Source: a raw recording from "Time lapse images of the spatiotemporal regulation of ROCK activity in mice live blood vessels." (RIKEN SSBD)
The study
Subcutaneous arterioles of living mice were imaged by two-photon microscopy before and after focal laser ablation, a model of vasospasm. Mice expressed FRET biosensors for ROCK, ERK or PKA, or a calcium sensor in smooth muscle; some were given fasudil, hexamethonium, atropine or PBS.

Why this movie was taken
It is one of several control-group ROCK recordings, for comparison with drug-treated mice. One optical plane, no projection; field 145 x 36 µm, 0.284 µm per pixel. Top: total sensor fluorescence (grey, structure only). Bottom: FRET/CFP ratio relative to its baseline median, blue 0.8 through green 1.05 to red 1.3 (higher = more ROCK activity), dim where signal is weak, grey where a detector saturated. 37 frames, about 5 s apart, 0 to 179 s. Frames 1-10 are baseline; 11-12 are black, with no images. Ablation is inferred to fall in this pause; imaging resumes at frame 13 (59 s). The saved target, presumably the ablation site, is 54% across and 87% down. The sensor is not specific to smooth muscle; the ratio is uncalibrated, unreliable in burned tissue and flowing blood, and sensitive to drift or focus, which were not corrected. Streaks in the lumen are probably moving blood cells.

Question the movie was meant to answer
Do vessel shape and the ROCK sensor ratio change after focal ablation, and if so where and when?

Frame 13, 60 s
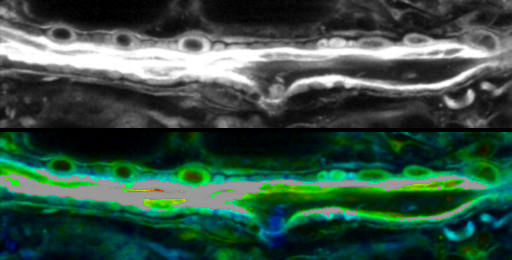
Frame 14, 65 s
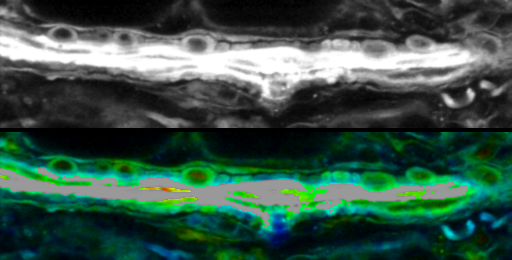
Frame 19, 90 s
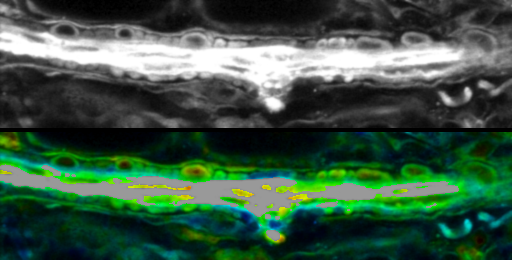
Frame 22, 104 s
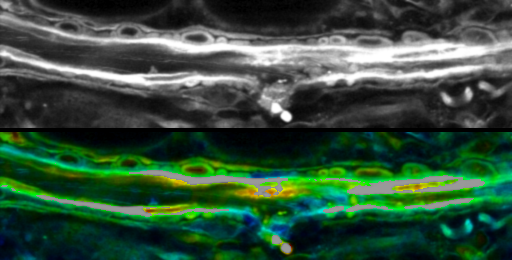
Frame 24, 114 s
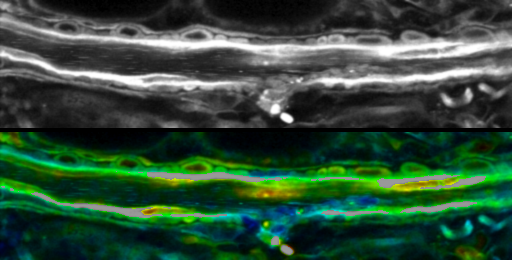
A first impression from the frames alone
The flank that closed first reopened first; the last to close was the last to open. Seen: one flank is shut at 60 s while the other keeps a 6-7 µm channel that shrinks to a slit by 65 s. At 99-104 s the first flank opens, while the far part of the other stays a slit until about 109-114 s and is still the tightest at 124-134 s. Inference: a uniform spasm should not be ordered like this. The first flank may lie nearer the pressure source, with blood trapped beyond the wound holding the other side open briefly. Muscle tone or wound position could also differ between the sides.

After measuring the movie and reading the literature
One side of a wounded arteriole reopens first
In this one movie, the side of a laser-wounded small artery that was already shut when filming resumed was also the first to refill widely, and the direction of moving blood cells suggests, without proving it, that this was the side facing the incoming blood.

What cannot be shown comes first. Blood pressure and flow direction were not recorded, only one plane was imaged, and closing on the left happened during the unfilmed pause. The complete order, first to close and first to open, was seen in one movie and could not be tested in the five others opened.

Within that movie the order is real. At 60 s the left flank had no measurable lumen, while the far right kept about 6 µm. By 65 s the right was a slit at most. At 104 s the left had widened to 6-7 µm; the right reached roughly 4-5 µm at 114 s. A second measure puts the 5 µm threshold at frames 22, 23 and 25 for left, near right and far right. Two corrections apply. The far right retained a thin slit, visible again before the left opened, so the order concerns wide refilling. At a lower threshold the delay is a single frame.

The most likely cause is that left is upstream and was reinflated by arterial pressure. Moving cells shift rightward between adjacent scan rows in 10 of 10 baseline frames, if the scan ran top to bottom. The weak signal at three rows reverses, and the right lumen after reopening is uninformative. Deposits lie mainly right of the wound by eye, but their brightness is not separate evidence, because the opposite wall is also brighter on the right.

Another vessel gives useful support. Its streaks run rightward in 10 of 10 frames, and its left flank fills as a blind sac while the neck beyond the wound stays narrow. Yet it kept a thin right slit while the left was shut, and its right wall showed a somewhat higher sensor ratio, so unequal muscle activity remains possible. In total the left widened first in three of five other movies, but flow was clear in only one of them.

Trapped blood beyond the wound is untested. Slower contraction on the right, or drainage, would look the same at 60 s.

The source paper was not found. The nearest work opened is a review describing threshold closure and sequential reopening of toned arterioles. Reopening from the pressurised side is therefore expected, and what is left is one example around a wound. Its practical message is modest: closure time in this model may depend on which side of the wound is measured.

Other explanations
1. Unequal muscle tone or relaxation time on the two flanks (about 20% as main cause). For: the far right stays tighter to 114-124 s. In other2 the sensor hue on the late-opening right was lower, meaning a higher ratio, by about 6-14 degrees from frame 16 on, which favours this rival, although it was already 2-6 degrees lower at baseline. Against: in the main movie the difference is mostly under 6 degrees, 11 at frame 13, with inconsistent sign. Hue is coarse and excludes saturated pixels.
2. Wound plug obstructing the passage rightward (about 50% as a contributor, compatible with pressure). For: deposits at the wound and rightward; plugs in other2-4. No removal test.
3. Focus or oblique section (about 15%). For: one plane, the right end leaves it at frames 14-19, and a slit could be the edge of a wider lumen. Against: both right walls are in view at frames 22-24 while the gap is narrow.
4. Experimenter orientation or chance. Flow direction was clear in 2 of 6 movies, so no association with flow can be tested across vessels.
5. Right flank closed later because contraction reached it later, or because it drained through the wound or downstream; as compatible with the one informative frame as trapped blood.

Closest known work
PMC12941644 (opened, keyword passages), nearest: review of arteriolar critical closing pressure. Same: toned arterioles shut at a threshold and reopen when inflow pressure exceeds it, bed by bed. Differs: whole vascular beds in shock, no imaging of two flanks of a wounded arteriole. Left as new: only this example of order on either side of a wound.
PMC7383902 (opened, keyword passages): intravital FRET biosensor review; the passages returned for vasospasm, arteriole, ROCK and constriction concerned cancer, not arteriole spasm.
PMC8395146 (not opened; search abstract): pial microspasms after subarachnoid haemorrhage by two-photon; reopening order not mentioned in the part seen.
PMC4188025 (not opened; search abstract): smooth muscle calcium FRET in mouse ear arterioles; no ablation.

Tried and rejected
Intensity of wound material left versus right: withdrawn, because the upper-wall control showed a similar asymmetry; only the visible deposits remain. Rank correlation of opening with position: weak (-0.18 and 0.18). Flow direction in other3, other4, other6, other7: unresolved or box-dependent; some boxes in a check and late masks in a check included wall or tissue. Other6 gave 6 of 10 rightward frames, other7 5 of 10. Trail speed at frame 23: peak positions too noisy. Artefact check: no averaging over time or projection was applied by the archive, but one plane, saturation, smoothing and the unfilmed pause all limit the result; the pause hides closing. Hexamethonium and the second PBS movie were not opened (limit of five).

